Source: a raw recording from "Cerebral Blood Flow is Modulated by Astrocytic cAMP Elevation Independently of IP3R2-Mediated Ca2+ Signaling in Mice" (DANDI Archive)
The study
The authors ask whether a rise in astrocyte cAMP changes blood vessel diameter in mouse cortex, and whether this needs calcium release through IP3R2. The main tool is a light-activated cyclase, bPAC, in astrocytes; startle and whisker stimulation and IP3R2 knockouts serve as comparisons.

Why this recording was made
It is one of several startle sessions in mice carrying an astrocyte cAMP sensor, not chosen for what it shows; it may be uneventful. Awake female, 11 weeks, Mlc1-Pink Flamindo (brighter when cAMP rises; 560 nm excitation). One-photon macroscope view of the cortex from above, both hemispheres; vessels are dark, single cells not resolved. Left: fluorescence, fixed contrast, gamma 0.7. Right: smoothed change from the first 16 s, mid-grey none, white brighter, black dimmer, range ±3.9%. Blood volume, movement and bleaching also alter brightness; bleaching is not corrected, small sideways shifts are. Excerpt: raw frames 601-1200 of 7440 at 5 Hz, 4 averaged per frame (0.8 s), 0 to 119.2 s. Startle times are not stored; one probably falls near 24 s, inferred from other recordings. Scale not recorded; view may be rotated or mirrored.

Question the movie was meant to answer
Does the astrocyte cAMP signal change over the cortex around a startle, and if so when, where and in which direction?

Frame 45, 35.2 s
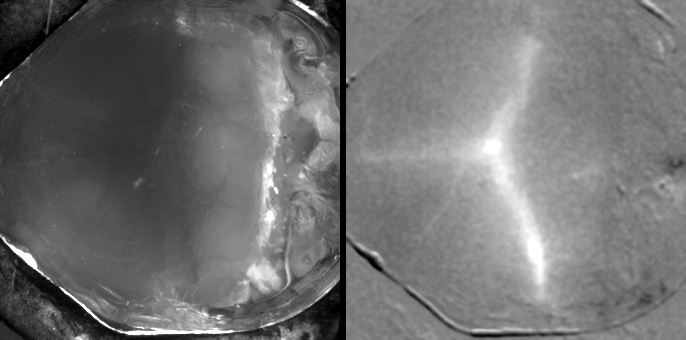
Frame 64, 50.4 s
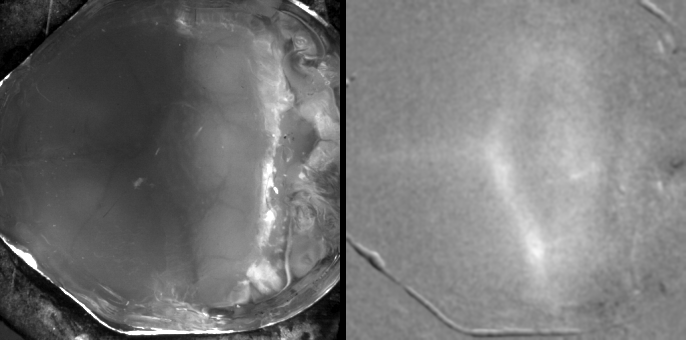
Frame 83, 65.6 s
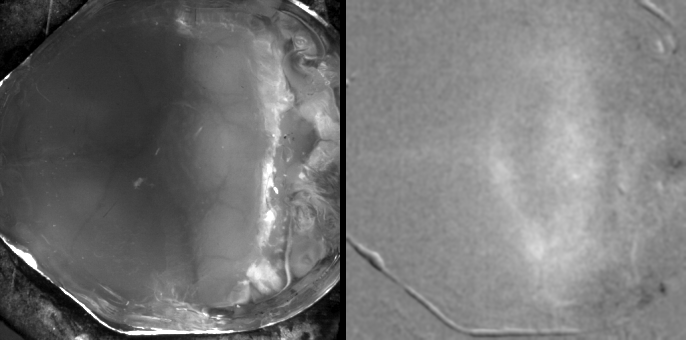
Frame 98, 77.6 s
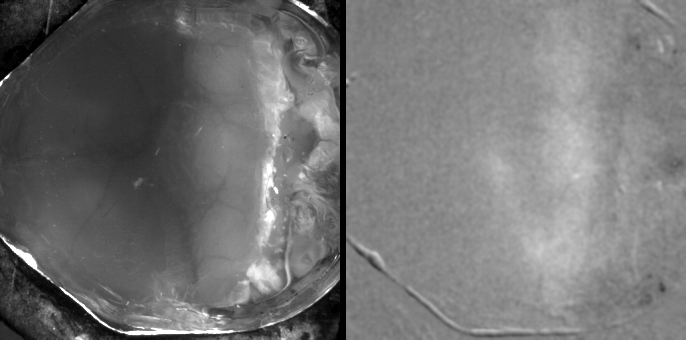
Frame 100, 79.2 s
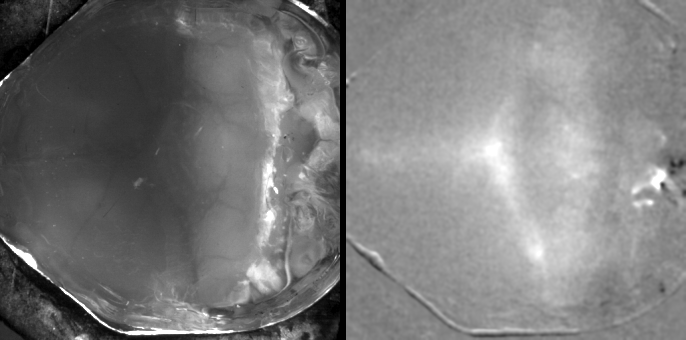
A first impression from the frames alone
A delayed, sustained posterior brightening is not copied in cortex. This tissue starts near baseline at about 34 s, about 10 s after the inferred startle, holds 1.7-1.9% through about 48-78 s, then declines to 0.7% by the end. The stronger sinus branch fades while it persists, and cortex gains only 0.3-0.4%. The slow build-up and long persistence would suit noradrenaline-driven cAMP in cerebellar astrocytes, including Bergmann glia, with a regional difference from cortex. Lower blood volume, altered focus or unequal sensor brightness and optical access fit equally well.

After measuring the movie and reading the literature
Startle leaves a slow glow over the cerebellum
In 5 of 5 awake mice carrying a cAMP sensor in astrocytes, tissue behind the large venous sinuses, probably the cerebellum, became and stayed brighter after a probable startle for roughly a minute or longer while the cortex barely changed; whether this is more cAMP in cerebellar astrocytes or locally less blood could not be tested.

What is missing comes first: no file offers an inert fluorophore, reflectance or drug control, so the cause of this signal cannot be settled here, and in the main movie a sinus-based test goes against the cAMP reading.

The observation itself holds. After the probable startle, tissue behind the diverging sinuses, most likely cerebellum by position (inference), brightens fast, dips to -0.75% at 29 s, passes baseline at about 34 s, holds about 1.8% from 48 to 78 s and is 0.7% at the end; the cortex ROIs hold 0.2-0.3%, although cortex beside the sinus gains over 1%. Residual shift, blur and bleaching cannot make it.

It is seen in 5 of 5 Pink Flamindo animals, strong in four and weak in 16130210 (0.53%), which also lacks the dip and delay and returns to baseline. Each animal contributes one excerpt around one inferred startle, with only about 23 s of baseline, so startle-locking is likely but not proven. Averaging four frames and smoothing cannot create a minute-long regional rise. The 24-s mark comes from the schedule, and earlier startles before the excerpt could have set the baseline level.

Sensor or blood? Fast transients are 1.4-1.8 times larger posteriorly than in cortex (upper limit 2.1), while the slow phase needs more than 4; a surplus over cortex remains in 5 of 5. One blood signal with unequal optical gain is therefore unlikely. Against the sinus, which itself rises slowly, a surplus remains in 4 of 5 but not in the main movie (0.25%, or -0.25% at the upper gain), and in 16130209 it is gone by the end. A free mix of cortex and sinus traces explains 57-91% of the variance. Vein patterns favour sensor light in 2 of 5 (16130209, 16130216) and say nothing in three. I put cerebellar astroglial sensor brightening at about 48%, with cAMP as its cause at about 40%, and regional blood loss at about 40%.

Nearest known work: with the same sensor a brief air puff gave no clear cortical cAMP rise, whereas prolonged vigilance did (PMC6981284), in line with the flat cortex. Arousal drives noradrenergic calcium signals in Bergmann glia (PMC7710743), so a cerebellar noradrenergic cAMP response is plausible but inferred. Inert GFP gives changes of about 1% from blood alone (PMC12119086). Ten searches found no report of startle-evoked cAMP in cerebellar astroglia in vivo; the source paper could not be opened, so it may show this. What is left as new is the slow posterior brightening itself, in five animals, with its cause open.

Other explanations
1) Regional, lasting fall of blood volume in the posterior tissue or overlying dura and bone: about 40%. For: the sinus rises slowly too and its scaled trace accounts for the main movie's plateau; bone and posterior edge rise 0.6-0.9% (blood or scatter); inert GFP shows about 1% haemodynamic changes that vary between areas (PMC12119086). Against: residual beyond the sinus in 4 of 5, and persistence after the sinus fades in 16130216 (posterior 2.44% vs sinus 0.32% at the end). 2) One shared blood signal with greater optical gain posteriorly: about 4%; contradicted in 5 of 5 by the gain test against cortex. 3) Focus, tilt or displacement: about 3%; shift, blur and sharpness tests negative in 5 of 5, but slow axial brightness change without blur is not excluded. 4) Other fluorophore effects (pH, autofluorescence): about 5%, untested.

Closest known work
PMC6981284 (opened, passages read) is nearest: same sensor, awake mice, startle-type stimulus; a 10 s air puff gave large astrocyte Ca2+ but no clear cortical cAMP rise, prolonged vigilance gave gradual sustained cAMP rises, and axon-evoked cAMP was blocked by propranolol. Same: little cortical change after a brief startle. Different: two-photon, AAV, auditory/parietal cortex, no cerebellar imaging in the passages read. PMC7710743 (opened, passages): arousal drives alpha1A-dependent Ca2+ in cerebellar Bergmann glia; Ca2+, not cAMP. PMC4488625 (opened, passages): review; noradrenergic Ca2+ in Bergmann glia and cortex; no in vivo cAMP in the passages read. PMC12119086 (opened, passages): inert GFP changes of about 1%, regionally varied, cortex; supports the blood rival. PMC10487464 (opened, passages): related work on astrocyte Ca2+ and blood flow; no cerebellum or cAMP-sensor passage returned. PMC5544736 (abstract only): the sensor. PMC4080721 (Paukert 2014): could not be opened. Left as new: a slow posterior Pink Flamindo brightening after a startle, absent or weak in cortex, cause unresolved.

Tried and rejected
Sinus as regressor: removes the plateau in the main movie, not in the other four. Joint fast-change fit of cortex and both sinuses leaves 1.29, 1.18, 2.51, 1.85, 0.34%, but its coefficients are collinear, some negative, so it is not used as evidence. Free level fit leaves only 0.06-0.46% at 48-78 s but is circular. Dark-pixel comparison over the broad box: same vessel-to-tissue ratio in fast and slow phases, uninformative. Vessel-flank contrast: in the main movie negative in the fast event too (-0.38%), hence a mask or edge effect; in 16130213 the response-defined mask is constant across phases and the anatomical contrast merely follows the signal; in 16130210 too weak. Calcium movie as control: no cerebellum in view. Half-rise time: 26-58 s by regressor, so no onset is claimed.

